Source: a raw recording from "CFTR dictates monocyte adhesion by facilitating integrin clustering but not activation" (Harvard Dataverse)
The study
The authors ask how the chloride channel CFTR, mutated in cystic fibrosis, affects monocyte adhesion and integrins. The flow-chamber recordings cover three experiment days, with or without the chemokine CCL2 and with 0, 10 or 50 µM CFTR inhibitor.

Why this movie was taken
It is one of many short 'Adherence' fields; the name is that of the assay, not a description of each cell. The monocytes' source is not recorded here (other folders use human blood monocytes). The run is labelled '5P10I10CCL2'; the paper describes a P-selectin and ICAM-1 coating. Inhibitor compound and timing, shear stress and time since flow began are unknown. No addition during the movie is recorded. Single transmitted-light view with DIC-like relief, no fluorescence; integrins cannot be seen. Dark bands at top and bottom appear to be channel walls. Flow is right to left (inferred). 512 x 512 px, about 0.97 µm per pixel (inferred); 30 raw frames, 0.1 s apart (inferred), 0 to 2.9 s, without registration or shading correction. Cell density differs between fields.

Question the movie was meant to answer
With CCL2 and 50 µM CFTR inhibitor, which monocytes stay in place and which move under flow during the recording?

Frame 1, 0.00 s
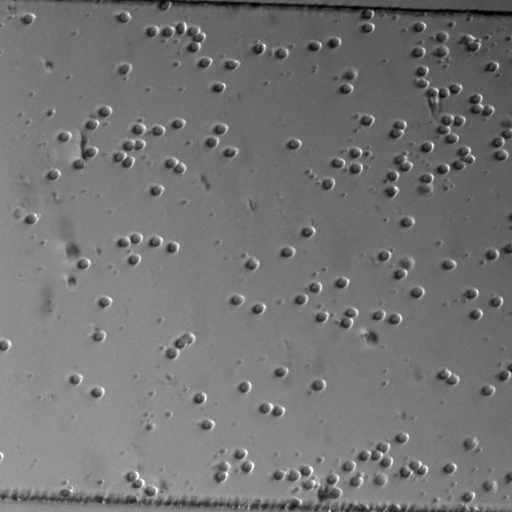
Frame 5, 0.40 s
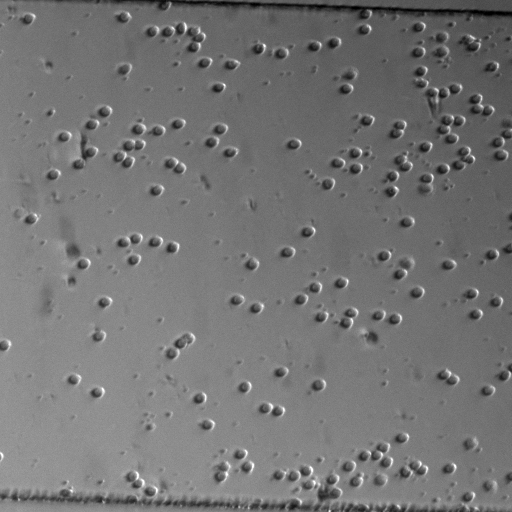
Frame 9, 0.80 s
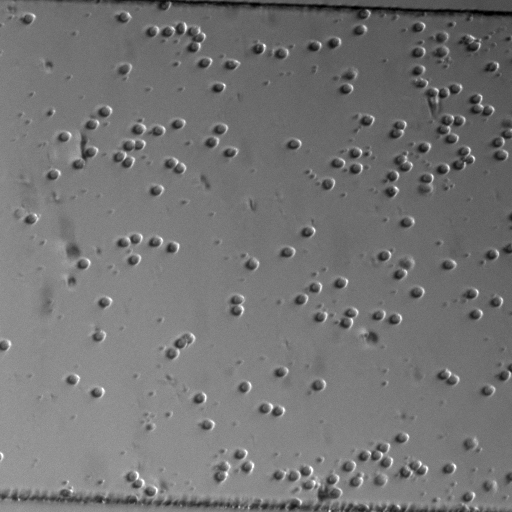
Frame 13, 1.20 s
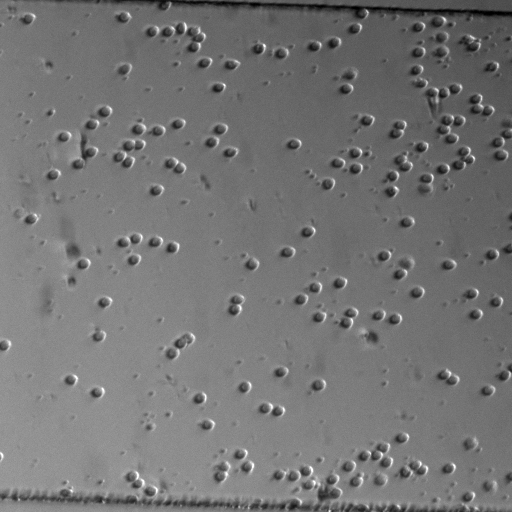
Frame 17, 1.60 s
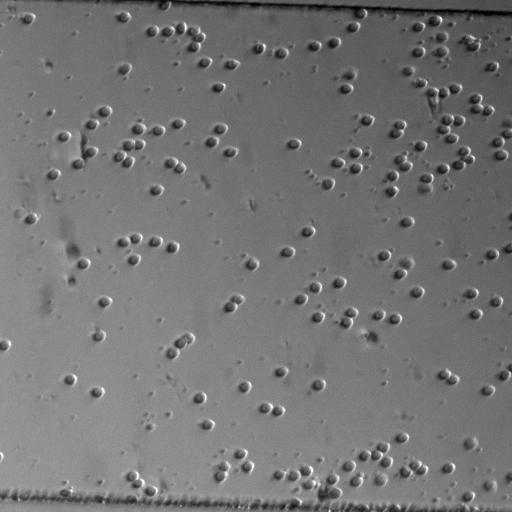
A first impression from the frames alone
Creep precedes every abrupt slip by a resident cell. All three resident monocytes that jump have already begun to creep. The mid-channel cell shifts about 2 µm in 0–0.4 s before its burst. The upper cell creeps about 2 µm in the 0.3 s before its jump near 1.6 s. The lower cell creeps about 2 µm in 2.0–2.4 s and pauses briefly before letting go at 2.5–2.6 s. None of the many monocytes that had been truly still is seen to jump. Adhesive failure here therefore looks progressive rather than purely random: a cell probably loses or stretches load-bearing bonds first, then gives way. If so, creep marks weakly bound cells, and a two-class 'stays or moves' score would miss the transition. With only three events, this may simply mean that weakly bound cells creep and also slip.

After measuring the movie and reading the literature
Only already-creeping monocytes jump, as rolling predicts
In six short movies, all ten monocytes whose jump could be tested were already creeping downstream, and none of 517 slow or still cells jumped; whether the creep builds up towards the jump was not shown, and uneven rolling of loosely held cells explains both.

Tests against the strong reading come first. If creep were progressive failure, it should accelerate before a slip. It does so significantly only when the last 0.1 s is counted (11 of 12 events); without it the figure is 8 of 12, p=0.11, or 4 of 7 without one unconfirmed folder. Tracks run backwards show the same rise. Mechanism could not be tested at all: bonds, tethers and integrins are invisible, and the recordings are too slow to separate the last creep step from the slip.

What is seen is a clear division. Most monocytes are arrested and a minority creep: 458 below 0.1 µm/s, 103 above 0.5 µm/s, only 14 between (six movies). The reader's three slips are real, and each cell moved 2.1-2.4 µm in the 0.4 s before. The upper and lower cells crept from the first frame; the lower one does not pause.

Classed by their first 0.5 s alone, 10 of 112 creeping cells later jumped more than 3 µm in 0.1 s, and 0 of 517 slower cells did (main plus five opened movies). The same holds when the last interval before the jump is left out. The tracker finds synthetic jumps of still cells 7 times of 7, and no still track vanishes.

Could processing have made this? Frames are raw, with no projection or registration, and drift is nil. But exposure averages within a frame: one landing frame shows a doubled cell, so part of a slip can appear as creep in the step before. That can create the apparent acceleration; it cannot create the still-versus-creeping division. The 3 s excerpt hides rare slips of still cells; the upper bound is 0.6% of cells per clip.

Creep is a weak forecast: 102 of 112 creeping cells did not jump, and faster creep did not clearly raise the risk. Creep continues after jumps, and in 8 of 9 paired events is greater after than before, so it is not only a prelude. Against my reading, pre-jump creep beats the cell's own usual rate in 11 of 13 events (p=0.03), and one or two cells do ramp up.

Uneven slow rolling is the simplest account. Cell texture changes with distance travelled, which fits rotation without proving it. Microjumps after tether breakage are known for neutrophils on P-selectin (PMC4928115). What is left as new is a count in monocytes: jumps come from cells already moving. The source paper could not be read.

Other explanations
1. Progressive failure (bonds lost, creep accelerates until release), about 15%. For: final 0.2 s faster than the 0.2 s before in 12 of 13 (p=0.002) or 11 of 12 (p=0.003; 6 of 7, p=0.047 without other6); the lower main cell ramps over about 0.8 s; one other6 cell goes from about 0.05 to 0.4-0.5 µm per step, then 8.3 µm. Against: leaving out the last step, 8 of 12 accelerate (p=0.11; 4 of 7, p=0.22 without other6; median slightly positive, +0.15 and +0.10 µm; mean -0.13); within-track rank 0.63, p=0.067; time-reversed tracks show the same rise; a doubled landing frame shows slip within an exposure, so the last step may contain slip. With 7-12 events this is not excluded, only unsupported.
2. Push by a neighbour, under 5% as a general cause: neighbours are 9-54 µm from jumpers, and some are isolated; close contacts (9 and 11 µm) remain possible contributors in two events.
3. Tracking, drift or display artefact, under 1%.
4. Inhibitor-specific weak adhesion: untested. One jump in the untreated field shows only that the inhibitor is not required.

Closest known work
Nearest: PMC4928115 (opened, passages): neutrophils rolling on P-selectin make a forward 'microjump' when a tether breaks (displacement 1.7 times larger, n=22); several breaks within about 0.5 s give a very large jump. Same: rolling interrupted by jumps on P-selectin. Different: mouse neutrophils, 10 dyn/cm2, visible tethers. Left as new: only the count that jumps come from creeping and not from still monocytes.
PMC8230032 (opened, passages): review; velocity rises suddenly after tether breakage, rolling down to about 2 µm/s. Neutrophils; no creep-before-slip statistic in the passages.
PMC7013535 (opened, passages): theory with firm-adhesion and rolling states set by shear.
PMC5349612 (not opened, search abstract): rotation tracking of rolling cells, the method needed to settle rolling against sliding.
PMC13685610 (opened, passages): same group, integrin clustering in the rolling-to-arrest transition.

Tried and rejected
- Acceleration before jumps: significant only with the last frame included; not significant without it, and mirrored in time-reversed tracks.
- 'Brief pause' in the lower main cell: absent.
- My first hazard table counted the last interval as creep, which could have let the slip leak into its own predictor. Repeated without it: still none from cells below 0.5 µm, but the rise in risk from 0.5-1 to 1-3 and >=3 µm disappears in the six movies.
- Raw patch correlation as a rotation test: uninformative, DIC shading dominates; replaced by mean-subtracted residual.
- Poorly matched tracks (correlation about 0.5) with apparent jumps, four of them, were not scored; they look like mislinks or edge objects.
- Jump rates by treatment: not compared, too few events.
- other6: on disk, not opened by me, view refused; identity unconfirmed, so headline counts leave it out.

